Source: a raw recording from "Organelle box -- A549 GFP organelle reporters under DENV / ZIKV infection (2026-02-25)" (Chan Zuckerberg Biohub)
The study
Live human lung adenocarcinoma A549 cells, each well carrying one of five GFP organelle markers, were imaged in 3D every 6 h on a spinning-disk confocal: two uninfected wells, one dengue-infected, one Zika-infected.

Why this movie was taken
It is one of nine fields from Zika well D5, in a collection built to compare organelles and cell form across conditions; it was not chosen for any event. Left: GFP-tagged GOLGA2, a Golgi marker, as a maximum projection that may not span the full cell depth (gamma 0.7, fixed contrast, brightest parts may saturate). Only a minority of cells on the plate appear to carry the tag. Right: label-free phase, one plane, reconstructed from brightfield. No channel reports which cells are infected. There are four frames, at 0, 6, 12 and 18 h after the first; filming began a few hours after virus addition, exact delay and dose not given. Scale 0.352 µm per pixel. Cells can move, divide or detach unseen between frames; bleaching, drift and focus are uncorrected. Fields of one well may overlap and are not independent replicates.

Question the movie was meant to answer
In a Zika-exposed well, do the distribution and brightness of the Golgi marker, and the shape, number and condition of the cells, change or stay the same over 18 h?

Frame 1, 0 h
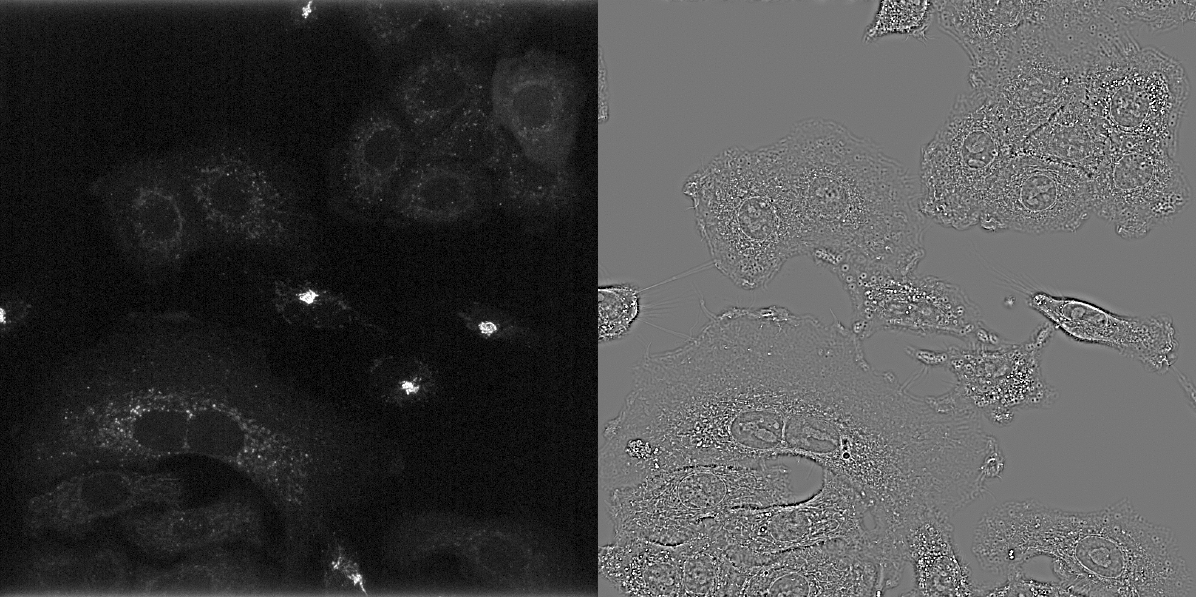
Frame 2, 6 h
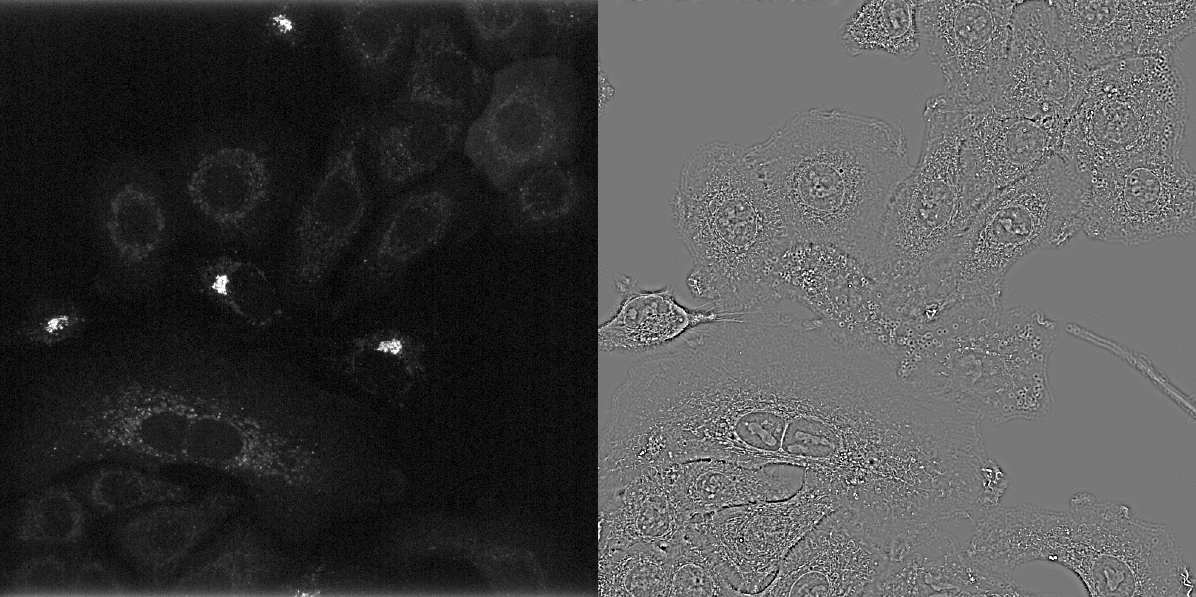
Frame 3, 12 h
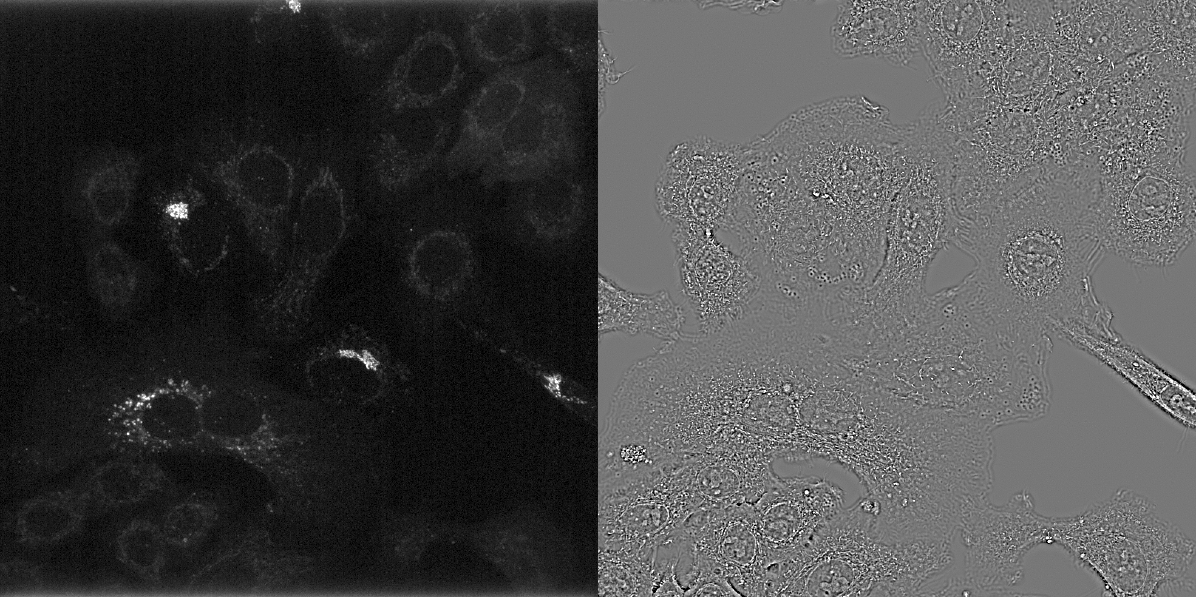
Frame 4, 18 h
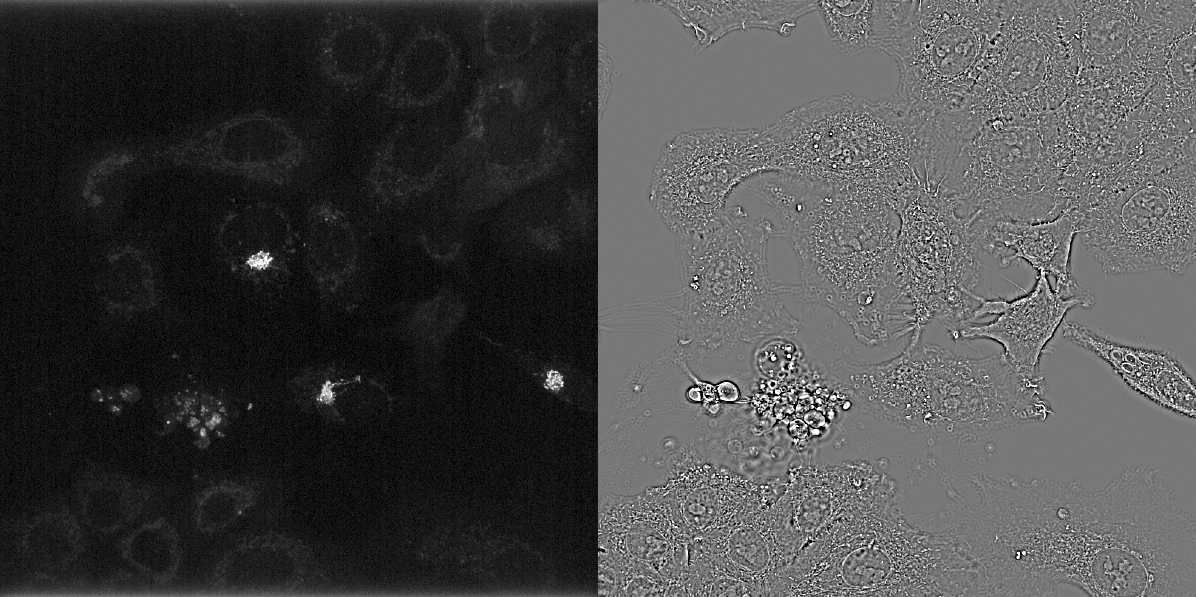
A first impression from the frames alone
Puncta brighten beside only one of two nuclei before the whole cell dies. Seen: at 0 and 6 h, fine puncta flank both nuclei. At 12 h those around one nucleus are fewer, larger and clearly brighter, while those beside the other look sparser and streaky. At 18 h the cell is a heap of blebs. Inference: one lysosome-like or Golgi-derived population may have enlarged locally, or moved from one side to the other, before a death that was not local. A sharp line between the nuclei leaves open that these are two closely apposed cells, with one stressed first. A Zika factory confined to one side of a shared cytoplasm is possible but unsupported here. It is one cell with 6 h gaps.

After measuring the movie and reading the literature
Granules brighten on one side before cell dies
In one very large two-nucleus cell, faint glowing granules became fewer, larger and mostly one-sided by 12 hours, and the cell was a heap of blebs by 18 hours; a milder, similar shift in one uninfected cell that appears to survive means neither Zika nor approaching death is shown to be the cause.

In 1 of 1 main-movie cell, at one time point, granules became one-sided before death. Two tests limit this. Resampled intervals overlap between 6 and 12 h (0.43-2.56 and 1.01-12.94), and the z-stack test cannot be run on a maximum projection.

The cell is very large and flat, with two touching nuclei and faint perinuclear granules. With gamma undone, left/right granule signal is 1.17 and 1.03 at 0 and 6 h and 3.70 at 12 h, and stays above 2.3 under every threshold, region and line tried. From 6 to 12 h left granules fall from 60 to 45 as their contrast doubles; right granules fall from 61 to 33. Uneven lighting is unlikely: nuclear backgrounds match and neighbours do not brighten. Projection is not excluded: stacked granules would merge, a limited depth could hide others, and the left nucleus alone loses a third of its coarse phase contrast. By 18 h a bleb heap lies there.

What the granules are is untested. The cell has no bright ribbon, unlike one tagged two-nucleus giant in an uninfected well, and its haze (38-49) is nearer one dim cell (36) than that tagged one (19-23). Endogenous lysosome-like granules are the likeliest source, but a weak, scattered Golgi tag remains possible.

Does the shift mark Zika or death? Of three two-nucleus dim cells measured at two times, two became fewer-granuled, larger-granuled and more one-sided: this one and an uninfected cell in B5 (61 to 54 objects, 15 to 24 px, best one-sided fraction 0.65 to 0.77). The third, in ZIKV_6, did the opposite (72 to 140 objects) and died. So the shift preceded 1 of 2 deaths and occurred in 1 of 1 apparent survivor. B5 is an imperfect match: its peak brightness fell (323 to 287), it was already uneven, and its later identity is by eye. Two dim one-nucleus cells in uninfected1_6 hold 82-87% of signal on one side, so one-sidedness alone is ordinary.

Blebbing deaths were seen by eye in both other Zika fields opened. In three uninfected fields none was clear, though a small dark clump sits at one edge of uninfected1_6. This was not blinded. Two apposed cells or a Zika factory lack supporting labels; published Zika compartments were shown with ER and viral markers.

The record has no paper. The nearest result I opened is rising green autofluorescence under lethal stress in HeLa populations; only the one-sidedness would be new. I read this as one real, probably ordinary event of unproven cause.

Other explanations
1. Stress-related lysosome enlargement or rise in autofluorescence before death, starting on one side (15%). For: puncta total up 63% from 6 to 12 h and death within 6 h. Against: only 18% above 0 h; the ZIKV_6 cell died without it; the B5 cell shows a milder shift and appears to survive. Missing test: lysosome and caspase labels.
2. Focus, cell height or the maximum projection (13%). For: left nucleus phase contrast falls by a third while the right does not; both nuclei look blurred; granules at different heights merge in projection, and a limited depth could hide right-side granules. Against: nuclear background equal on both sides, neighbours unchanged, no intensity averaging known. Missing test: z-stack.
3. Weakly tagged cell with a scattered Golgi that gathered on one side (12%). For: a tagged ZIKV_2 cell appears to scatter its Golgi. Against: no ribbon, haze level, similar puncta in untagged-looking uninfected cells. Missing test: Golgi stain.
4. Two apposed cells, one affected first (7%). For: bright line between nuclei; left-only phase change. Against: the same line in other two-nucleus cells, including uninfected; one outline, no membrane seen crossing the cytoplasm. Missing test: membrane label.
5. One-sided Zika replication site (1%). No viral or ER label.

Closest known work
Nearest opened: PMC6092379 (passages): green autofluorescence rises in hypochlorite-treated HeLa cells. Same: green autofluorescence rising under lethal stress. Differs: flow cytometry, no position within the cell, no virus. Left as new: only the one-sidedness in a two-nucleus cell.
PMC10754076 (opened, passages): Zika gathers ER into perinuclear compartments that merge, becoming fewer and larger. Differs: ER reporter with viral markers.
PMC6199859 (opened, passages): staurosporine makes flat, multinucleate A549 giants. Differs: drug-induced; no granule asymmetry in the passages read.
PMC7349056 (opened, passages): wild-type A549 showed no Zika-induced loss of confluency after 6 days at MOI 0.1. Differs: dose, no giant cells mentioned in the passages read.
PMC8610251 (abstract only): lysosome fusion over fission gives fewer, larger lysosomes. Differs: drug-driven, not one-sided.
PMC3284545 (abstract only): autofluorescence rises after radiation.
My searches found no paper on one-sided granule brightening in a two-nucleus cell before death.

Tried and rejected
- Uneven lighting or haze: rejected (equal nuclear backgrounds).
- Global brightening or display scaling: rejected (island dims slightly; darkest block 12.5-14.7).
- Choice of line, threshold or ROI: rejected by a sweep.
- Pure left-right transfer within the imaged depth, 6 to 12 h: not enough alone (right loss 16-35% of left gain); entry from the thin periphery or outside the projection is not excluded.
- Zika-specific: not supported (a milder shift in uninfected B5).
- Death must follow: not supported (B5 cell appears to survive).
- Nuclear phase texture as a death sign: unresolved, and my first version understated it. Fine SD is flat from 6 to 12 h (35.4/35.4, 28.8/29.4) but left coarse SD falls from 4.00 to 2.66.
- Not run: resampling of the B5 cell, dengue movies, a blinded death count, z-stacks.

